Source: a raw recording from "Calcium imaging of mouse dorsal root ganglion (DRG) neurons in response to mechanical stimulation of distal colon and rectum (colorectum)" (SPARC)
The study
The colorectum, spinal nerves and T12 to S1 DRGs are removed together and kept in warm Krebs solution. The colorectum is distended, sheared by fluid flow or perfused with chemicals while one whole ganglion is filmed, to find which neurons respond and where they lie.

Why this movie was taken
It is one of many recordings across mice, ganglia and stimuli, not chosen for what it shows. It films the L1 DRG of a male, 18 weeks, zymosan group (treatment details not given). VGLUT2 sensory neurons express GCaMP6f (brighter when calcium rises); only a small share serve the colon. The stimulus, read from the file name, is probably graded distension (15 to 60 mmHg); onset times are not recorded. Top: widefield fluorescence, reduced in size. Bottom: the same field, aligned, showing local rise over baseline relative to surroundings (black none, white 4%), lightly smoothed; it hides field-wide changes, and movement, focus shifts, debris or dust can light it up. 175 frames, one kept in 12, about 0.2 s apart over about 35 s (timed from this mouse's other recordings); brief events can be missed. Scale unknown.

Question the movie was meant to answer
Does calcium change in any neurons of this ganglion during the recording, and if so where and when?

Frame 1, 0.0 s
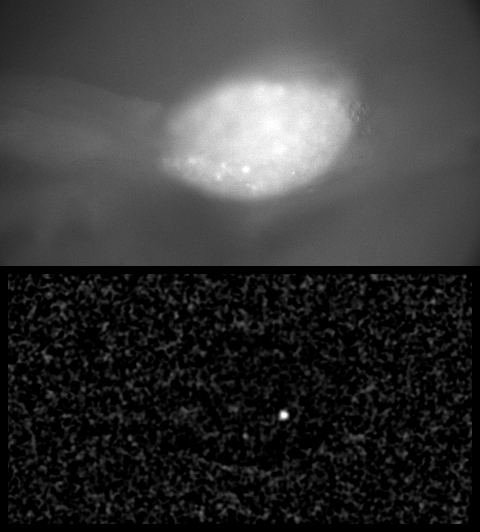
This L1 dorsal root ganglion holds the cell bodies of sensory neurons whose axons reach peripheral tissue on one side and the spinal cord on the other. Only a small share of them serve the colorectum. In colonic afferents, stretch is known to open mechanically gated channels in the endings. If spikes follow, they can invade the soma, open voltage-gated calcium channels and brighten GCaMP6f, which dims over about a second or so as calcium is cleared. The experiment probably asks which somata respond to graded distension; zymosan is commonly used to sensitise such afferents.

The ganglion is almost entirely quiet now, with one exception. A compact, soma-like spot in its interior is already well above its own baseline, most simply a neuron with raised calcium. Because it is active at the first frame and stimulus timing is unknown, the cause could be distension, spontaneous firing or an earlier event. The small bright bodies along one margin are probably neurons with high resting fluorescence or in better focus. They show little local rise, except perhaps a faint one at the brightest, which is too weak to separate from noise or slight movement. The broad glow is mostly out-of-focus fluorescence from packed cells, so its brightness does not indicate activity.

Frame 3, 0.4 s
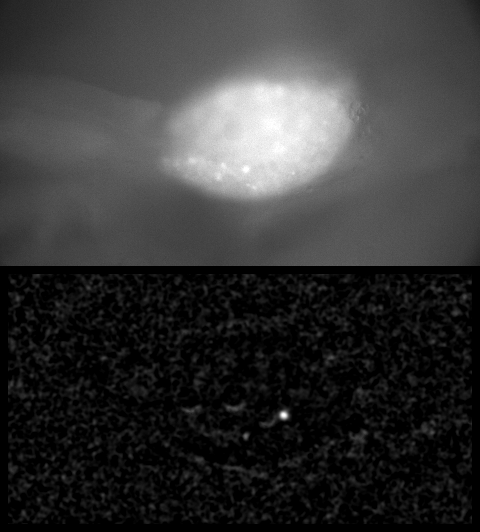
The same interior neuron still holds raised calcium: its compact spot remains well above baseline at 0.4 s. It looks marginally smaller, but the difference is within frame-to-frame noise, and the display saturates at 4%, so a modest change from a higher peak would be hidden. Less than half a second is too short to separate slow GCaMP6f decay after an earlier burst from continued firing.

No other neuron clearly joins it. The faint rise at the brightest marginal body persists, so it is less likely to be random noise than the first note allowed, though slow drift or bleaching of a bright cell could explain it. Thin crescents are easier to see inside the ganglion now that the background grain is finer, with a faint line along its margin. The ganglion itself has not moved since 0.0 s, so these edge-like outlines show that it rests slightly away from the position used as baseline, not that cells have become active.

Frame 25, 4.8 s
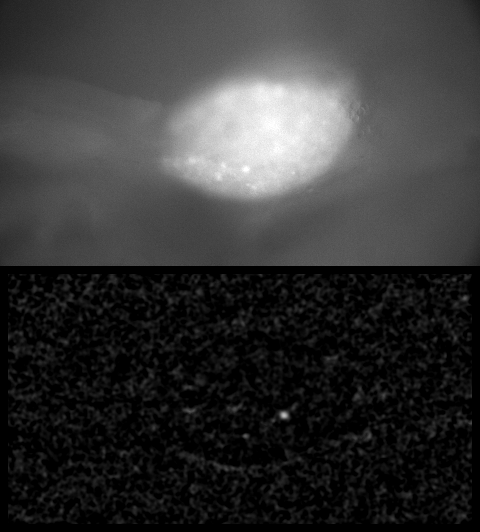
The interior neuron has probably kept firing, or fired repeatedly, rather than recovering from one burst. Its spot stays in place and well above baseline for over four seconds, whereas GCaMP6f in DRG somata usually returns to baseline within one to two seconds (PMC6513768). The signal dips from about 5% to 3% near 1.8 s, climbs to nearly 6% by 2.8 s, holds, then falls from about 3.8 s to half that by 4.8 s. The ganglion stays still throughout and neighbouring small neurons keep their sharpness, so the dip and recovery are not focus changes; they fit a pause and then renewed calcium entry outpacing clearance. Whether the latest fall begins a real recovery is not yet clear.

Sustained discharge would suit a slowly adapting afferent during held distension. However, the tissue shows no sign of a pressure step yet, and in another distension recording of this ganglion a neuron that follows the steps stays silent until about 6 s. Spontaneous firing, or activity left from before the recording, is therefore more likely.

No other neuron clearly joins in. The crescents, margin line and faint marginal spot stay in place, as expected from a constant small offset from baseline.

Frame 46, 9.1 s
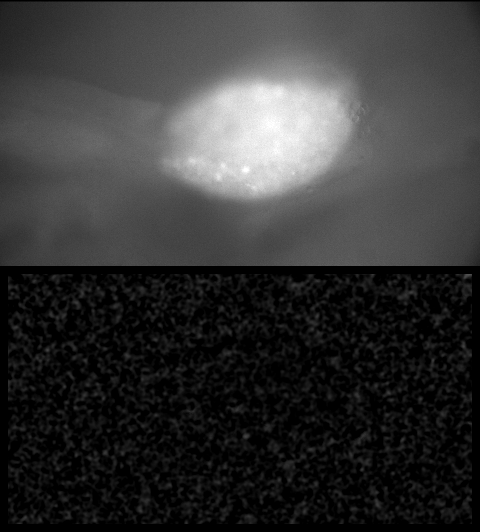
The interior neuron has probably stopped firing, or slowed so far that calcium clearance now wins. Its spot continues the smooth fall that began near 3.8 s, is barely visible at 6.8 s and is gone by 7.6 s, staying absent to 9.1 s. Taking more than three seconds, the fade is slower than the one to two seconds GCaMP6f usually needs in DRG somata (PMC6513768); firing may have tapered off, or a large calcium load built up during long activity may have taken time to pump out.

From about 5.6 s the ganglion shifts very slightly, by about 1% of its short axis, and by about 7.6 s the crescents and margin line have gone. The neuron had already lost over half its signal before this began, so movement does not explain its fade. The shift probably marks the first, gentlest distension step: in another distension recording of this same ganglion, a neuron first responds at 6.2 s. If so, the interior neuron fired before the gut was stretched and fell silent during stretch, the opposite of a distension response.

No other neuron clearly becomes active; a faint spot near the margin at 8.4 to 8.9 s barely exceeds the flicker.

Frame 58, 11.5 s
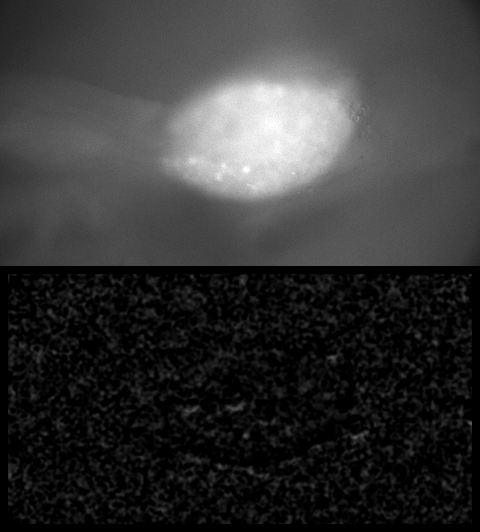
The ganglion stays without clear neuronal activity: no compact, filled spot like that of the earlier active neuron returns between 9.1 and 11.5 s. That neuron's calcium therefore seems to have stayed near baseline, as expected if it is no longer firing strongly.

What changes is tissue position. From about 9.9 s the ganglion eases back over about a second to the place it held in the first five seconds, and as it does so two thin, flattened patches strengthen together inside it, followed by weaker fragments along its margin. This is probably the end of the first distension step, about four to five seconds after the tissue first shifted; five-second steps are this preparation's published protocol (PMC6513768). Several neurons recruited together could also brighten at once, but calcium should fill their rounded somata. Because the ganglion now lies where it lay while the interior neuron was bright, and the spot is absent, position cannot have produced that early signal.

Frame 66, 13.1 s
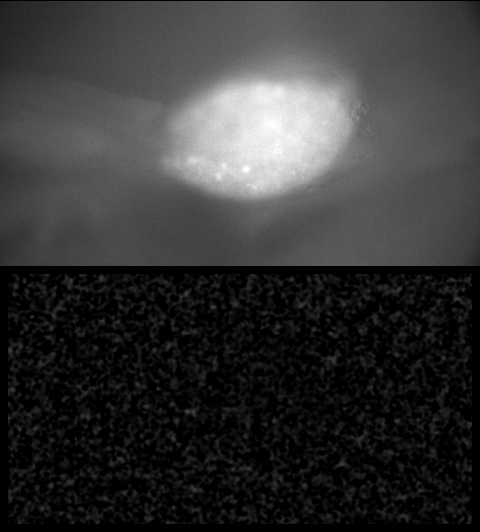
The ganglion shows no clear neuronal activity over this interval, and the tissue moves the other way. The two flattened patches inside the ganglion hold until about 11.9 s, then weaken together and are nearly lost in noise by 13.1 s, while the marginal fragments fade over the same period. Calcium clearance could also take about this long in two neurons, but the patches never fill out into rounded somata and they follow the ganglion's displacement, which begins to reverse at about 12.0 s.

This shift probably marks the start of a second distension step, about six seconds after the first. In another distension recording of this same ganglion, made at a different focal level, the tissue moves at the same moments and one neuron fires again from about 12.3 s. No neuron visible here does so.

The early active neuron stays dark throughout, so it has probably not resumed strong firing. Weak or sparse spiking could still be hidden below the noise.

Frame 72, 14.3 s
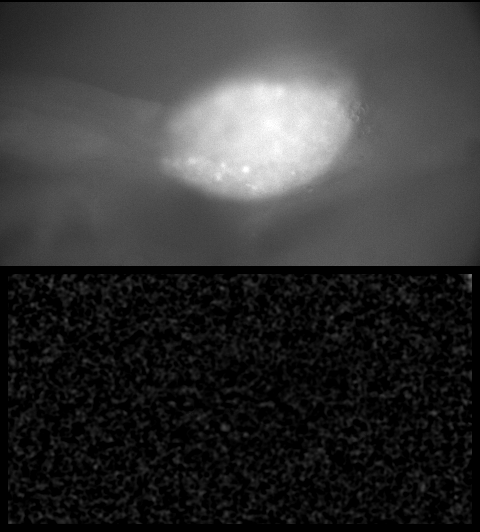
The ganglion stays quiet from 13.1 to 14.3 s: no soma rises clearly above the noise, and the early active neuron remains dark. That neuron has now gone more than six seconds without a detectable return, so its calcium has probably settled near baseline. If the tissue shift near 12 s marks a second distension step, the neuron is ignoring stretch that is stronger than the first. This makes an ending that adapted or lost its stimulus a less likely explanation for its earlier silence than the end of a spontaneous bout, although the stimulus itself is not recorded.

A very faint compact spot near the bright marginal neurons at 14.3 s is no stronger than the surrounding flicker, so it does not yet count as a response. The last traces of the flattened patches are gone, as the ganglion creeps on slowly in the direction it took at 12 s, by about half a percent of its short axis. The only growing signal lies at the far corner of the field, well outside the ganglion, so it is not neuronal.

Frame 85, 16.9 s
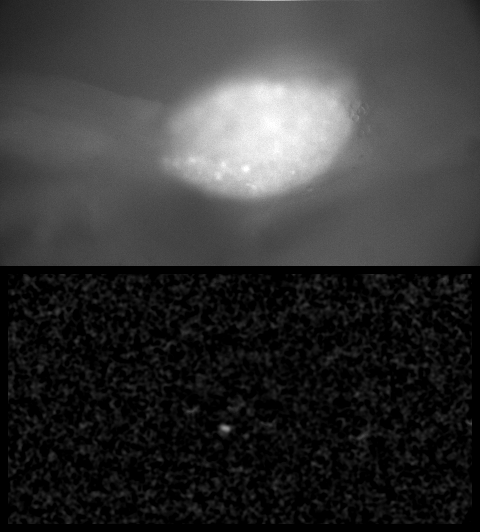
One of the small bright neurons along the ganglion's margin, or a cell overlapping it, may be starting to raise its calcium. A compact spot there stands out weakly at 15.1 s, sinks almost into the flicker by 15.7 s, then returns in the same place at 16.5 s and is clearly stronger at 16.9 s. Recurrence at one site makes the faint 14.3 s spot less likely to have been random noise than the last note suggested. Intermittent spikes, each adding a little calcium, followed by a stronger burst could produce this pattern.

The stronger rise begins within about 0.2 s of an abrupt tissue shift, by about 1% of the ganglion's short axis, between 16.5 and 16.7 s. This shift is probably the release of the second distension step, so the neuron could be responding to release, or the coincidence could be chance. Movement alone is a weaker explanation: the shift takes the ganglion back toward the place it held in the first five seconds and near 11 s, when this site was dark. The early interior neuron remains dark, so any new firing here is not accompanied by its detectable return.

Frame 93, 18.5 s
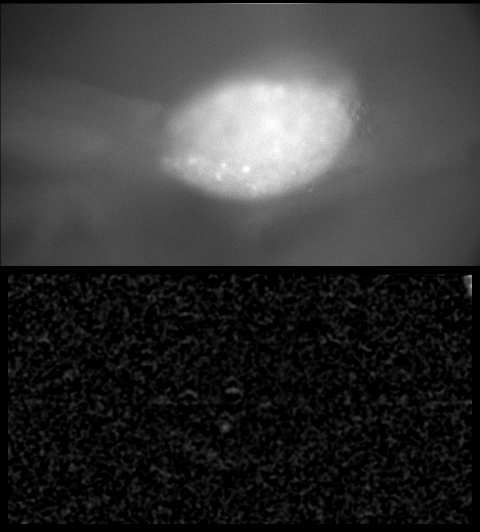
A neuron among the small bright bodies along the margin undergoes a calcium transient. Its spot strengthens in place from 16.9 s, peaks at about 5% around 17.5 to 17.7 s, has fallen by about half at 18.1 s and is a faint remnant by 18.5 s. A short burst of spikes, then calcium clearance, could produce this course. The spot overlaps one small resting body but lies slightly to one side of it, so the active cell may be a neighbour.

Movement does not explain it. From 16.9 to 18.3 s the ganglion lies where it lay in the first seconds and near 11 s, and this site was dark then; the other small bodies barely change. The steepest fall comes between 17.7 and 18.1 s, while the tissue is still. Only then, between 18.3 and 18.5 s, is the ganglion pushed abruptly the other way, and crescents reappear on the opposite sides of the same fixed marks. That push is probably the start of a third distension step, so this neuron fired between steps and was already recovering when stretch began. No other neuron clearly joins, so the ganglion shows no broad recruitment.

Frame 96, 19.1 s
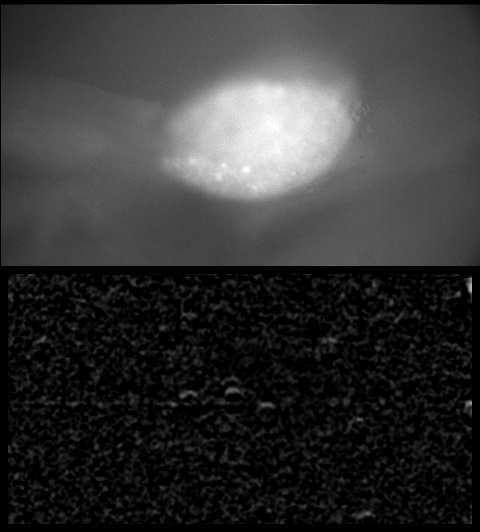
The marginal neuron's calcium has returned close to baseline: its faint remnant at 18.5 s weakens by 18.7 s and is lost in the noise by 18.9 s. Fading over a little more than a second from the peak near 17.6 s fits GCaMP6f dimming as a cell clears calcium after a short burst. Most of that fall came before the tissue moved, so movement can account for only the last trace.

No other neuron clearly becomes active, and the early interior neuron stays dark, although the ganglion is now displaced further than in either earlier shift, as expected if a stronger distension step has begun. The crescents strengthen and a third appears, but none fills out like a soma. Similar small streaks and a straight line also appear well outside the ganglion. They are fixed marks in the optics or camera, exposed as the ganglion moves past them, so they report movement rather than neuronal recruitment.

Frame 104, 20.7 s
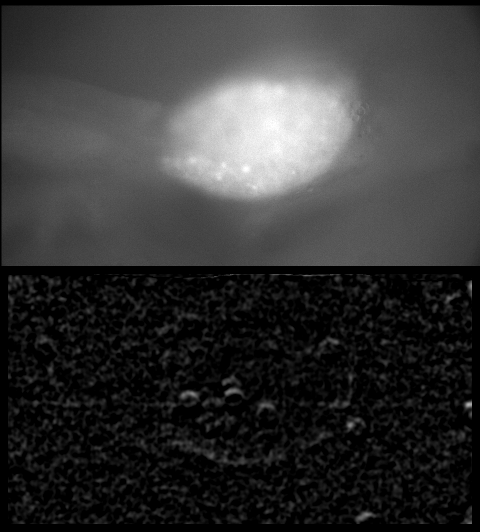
The ganglion is pushed further from rest without clear neuronal firing. The crescents strengthen gradually from 19.1 s, and from about 19.7 s a faint arc appears along one side of the ganglion's margin and persists to 20.7 s. Calcium rising in many cells at once would brighten filled somata scattered through the tissue, not trace its outline, so displacement fits better. A sudden push followed by slow creep would suit a gut wall yielding under a held pressure and pulling on the attached nerves. In another distension recording of this same ganglion the tissue moves in the same way at the same time, while a neuron at that focal level fires; the link to pressure is therefore probable, though pressure was not logged.

One small spot at the ganglion's far edge becomes more compact by 20.5 to 20.7 s. A neuron there could be starting to fire, but the spot grows from one of the fixed marks as the others strengthen, so movement explains it.

Neither earlier active neuron detectably returns. The marginal neuron stays quiet during what is probably a stronger stretch, which argues against it being a distension-sensitive afferent.

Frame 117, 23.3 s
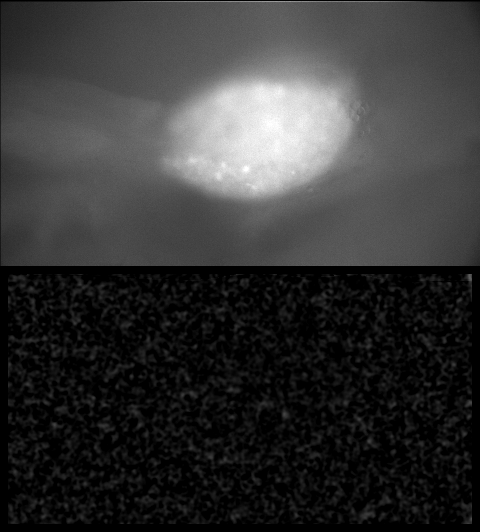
The ganglion is held displaced for about two more seconds, then springs back abruptly between 23.1 and 23.3 s, with no strong neuronal firing. The crescents and the margin's arc stay almost unchanged from 20.7 to 22.9 s, then vanish together by 23.3 s, when the background grain also drops, as expected if fixed optical marks line up with baseline again. Neurons clearing calcium would fade individually over a second or so, so this loss reports movement. The compact spot at the far edge disappears with the rest.

The hold, counted from the push at 18.4 s, lasted just under five seconds. That matches the five-second pressure steps published for this preparation (PMC6513768), so the return is probably the release of the third step.

A very faint spot at 23.3 s sits at the early interior neuron's own position. It is only about a quarter as strong as that neuron's first signal, but with movement artefact now low it is the strongest spot left inside the ganglion. The neuron may have fired a little toward the end of the hold; the signal is near the noise limit and displacement hides its onset.

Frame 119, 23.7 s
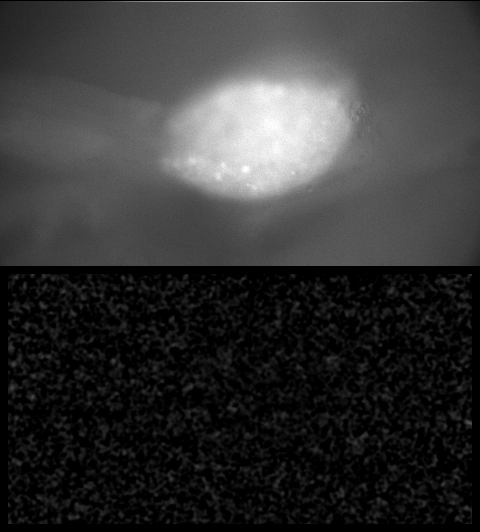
The ganglion stays almost quiet, with no neuron showing a strong calcium rise between 23.3 and 23.7 s. The faint spot at the early interior neuron's position is still just visible at 23.5 s, then sinks into the flicker by 23.7 s. A few spikes in that neuron, with calcium then being cleared, could give such a small signal. That it falls on a known active cell makes noise less likely, but it is too weak to count firmly as a response.

The crescents and margin arc stay absent, so the ganglion is close to its baseline position. This makes the silence elsewhere more informative than during the displacement: a strong transient should stand out now, although sparse spiking, or a rise shared across the field, could still be hidden. The release that brought the tissue back has not been followed within this half second by clear firing in any other cell.

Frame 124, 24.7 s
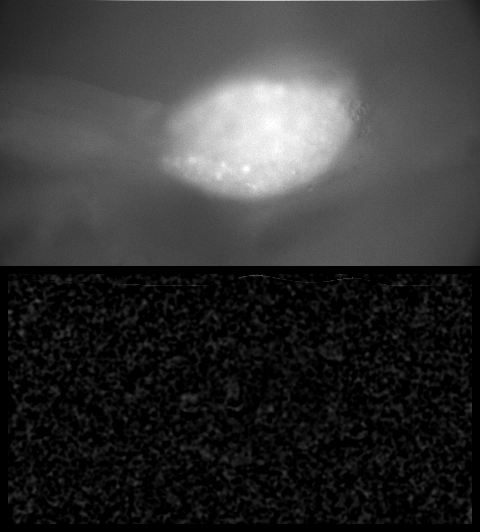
The ganglion settles slowly back toward rest after its abrupt return, still without clear neuronal firing. It creeps a further 1% or so of its short axis and comes to a stop at about 24.1 s. Two faint, flattened marks therefore return together inside the ganglion by 24.3 s and persist at 24.5 s, in the form they had during the first seconds. Two neurons starting to fire could brighten together, but calcium should fill their somata and build within them. A slow last creep is what stretched nerves and gut would show as they relax after tension is let go.

At 24.7 s the marks change outline, with weak haze beside them and thin lines along the edge of the field. The tissue itself has not moved by then, and the signal panel is smoothed over neighbouring frames, so this is not a new shift at 24.7 s. The haze is barely above the flicker, so weak firing beneath it cannot be excluded. The marginal neuron stays dark, and nothing firmer than the earlier trace appears at the interior neuron's position.

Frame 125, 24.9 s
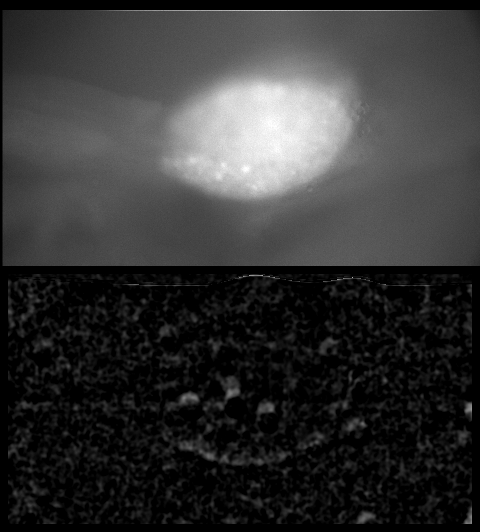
The ganglion is jerked sharply out of position between 24.7 and 24.9 s, by nearly a tenth of its short axis, and this movement, not neuronal firing, explains nearly all the new signal. Three compact patches inside the ganglion brighten together, but each has a dark, similar-sized void beside it on the same side. That fits fixed dark marks in the optics uncovering one piece of tissue and shading the next; calcium entering a soma would leave no such void. An arc also lights along the ganglion's margin and patches appear outside it, while the small marginal neurons blur, so focus has probably changed too. Filled, soma-sized spots alone are therefore not proof of firing while the tissue is displaced.

The tug comes about six and a half seconds after the last push and is larger, as a fourth and highest pressure step would be. In another distension recording of this same ganglion the tissue is jerked at the same moment and one neuron, at that focal level, fires strongly. Neither earlier neuron clearly returns here, though a modest response would be hidden now.

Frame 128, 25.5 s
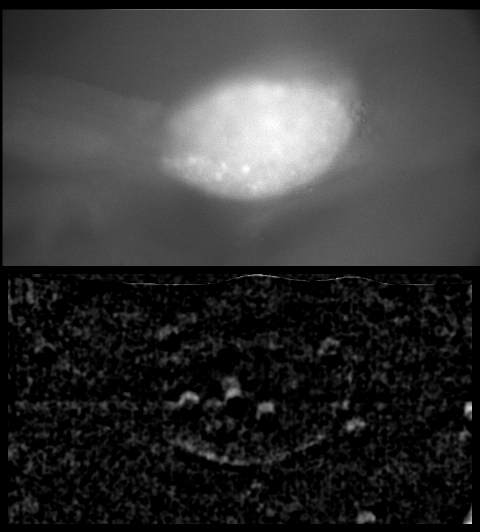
The ganglion is held in its new position after the jerk, with no clear sign of neurons firing. From 24.9 to 25.5 s the three patches inside it stay in place at similar strength, each still beside its dark void. One reshapes into an arch curving over its void, and paired bright and dark marks outside the ganglion also persist, where there are no somata to fire. Neurons activated together by the tug could stay bright this long, since GCaMP6f clears over about a second, but calcium would not create these matching voids. Persistence is therefore not evidence of firing while the tissue remains displaced.

The arc along the ganglion's margin narrows to a thinner line, probably as position or focus settles slightly. Sustained tension through the attached nerves could hold the ganglion here, but that is a guess. Neither earlier active neuron clearly returns; faint haze near the marginal neurons is too close to the flicker to count, and a modest response could still be masked.

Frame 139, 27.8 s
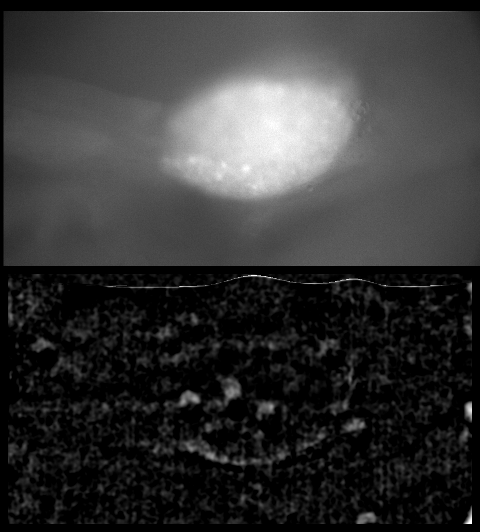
The ganglion stays displaced from 25.5 to 27.8 s and probably creeps a little further, with no clear sign of neurons firing. The three patches inside it have now lasted about three seconds since the jerk. One burst triggered by the tug should have faded considerably by now. Continued firing could sustain a signal, as it probably did in the early interior neuron, but all three patches hold similar strength and keep their dark voids, which favours displacement.

The arc extends along more of the ganglion's margin, and a thin line strengthens along its far edge. Because these follow tissue edges rather than somata, a small further shift or focus change fits best. A slow creep after a sudden step could be the attached nerves or gut relaxing under steady tension, but that is a guess. Neither earlier active neuron detectably returns, though weak firing could still be hidden.

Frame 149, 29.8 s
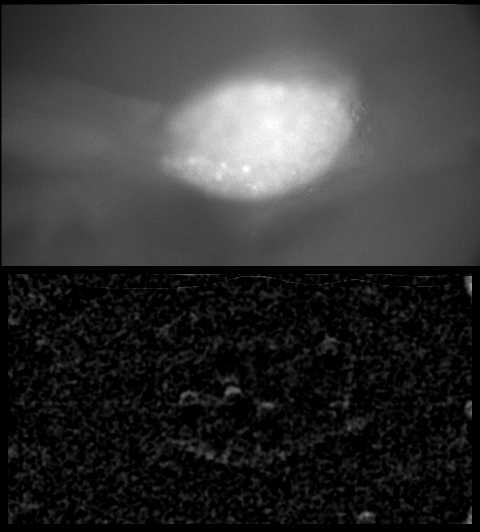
The ganglion stays displaced until 29.6 s, then springs about two-thirds of the way back within 0.2 s, by 29.8 s, with no clear sign of neurons firing. The three interior patches hold beside their dark voids, then shrink together to thin crescents, as the margin's arc and the patches outside the ganglion fade too. Calcium clearance in separate somata would be slower and would not keep step with marks where there are no neurons, so this collapse strengthens the movement reading of the jerk at 24.9 s. The remaining crescents show that the return is incomplete.

No filled spot outlasts the release, so the hold of just under five seconds leaves no detectable calcium rise behind it, though a brief transient during it could have been masked. Faint haze near the marginal neurons is close to the flicker and may be leftover arc. The hold matches the five-second pressure steps published for this preparation (PMC6513768), so this is probably the release of the last step, 60 mmHg if the usual order was followed. No neuron in focus here responded detectably to it.

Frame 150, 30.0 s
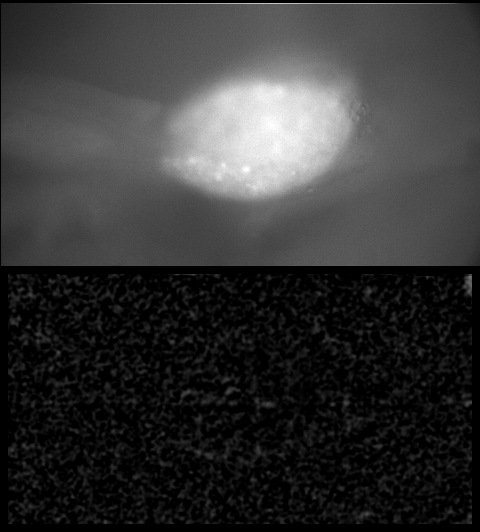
The ganglion recoils further, reaching about three-quarters of its return by 30.0 s, and no neuron is left with a clear calcium rise. The three interior crescents fade together to traces barely above the flicker, and the paired marks outside the ganglion fade with them: after the fast spring, the tissue is now slowing as it nears rest. The haze beside the marginal neurons also drops to flicker within 0.2 s, faster than GCaMP6f usually dims, which supports leftover movement signal over firing there.

With the artefact now low, the silence says more. Strong firing late in the hold should still leave some raised calcium about a third of a second after release, yet neither earlier active neuron nor any other shows it. An early, brief transient could have cleared unseen, and sparse spiking could still be hidden. So far the release itself brings no detectable firing.

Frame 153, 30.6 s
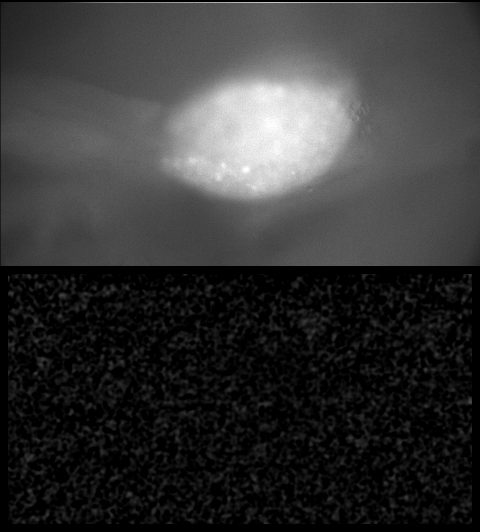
The ganglion rests close to its baseline position with no detectable neuronal firing. The last traces of the interior crescents sink into the flicker by 30.4 s, so the recoil described in the last note is now essentially finished. Neither the early interior neuron nor the marginal neuron rises above the noise, and no other soma does.

This extends the silence to about a second after the main release. A strong burst triggered by that movement would probably still be visible, since GCaMP6f takes about a second or so to dim, so a vigorous response to the release is now less likely. Sparse spiking, or a rise shared across the field, could still be hidden.

A faint, diffuse haze appears at 30.4 s and stays at 30.6 s in the blurred glow just beyond the ganglion's margin. It barely exceeds the flicker and has no soma-like outline, so a slight focus change is more likely than a deep neuron firing.

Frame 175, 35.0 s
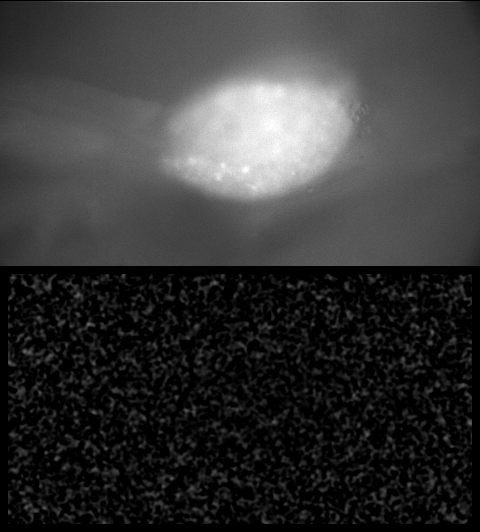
The ganglion ends the recording close to its resting position, with no clear neuronal firing from 30.6 to 35.0 s. Faint local rises recur from about 32.0 s where two of the fixed optical marks cross the ganglion, the same places that showed crescents in the first seconds. They grow as the ganglion completes its slow return past the baseline position, so they report the tail of the recoil rather than spikes in the marginal neurons, whose own positions stay at the noise level. The haze beyond the margin also stays weak and does not build. The coarser grain at 35.0 s covers tissue and empty field alike, so it is noise rather than recruitment, though it would make a weak response harder to see.

The early interior neuron shows no return here. It remains the clearest case of real activity, followed by the marginal neuron near 17.6 s. Such sparse activity would suit the small share of neurons serving the colon, but neither fits a distension response: judged by the tissue's movements, the first was already fading before the first probable step, and the second fired between steps.

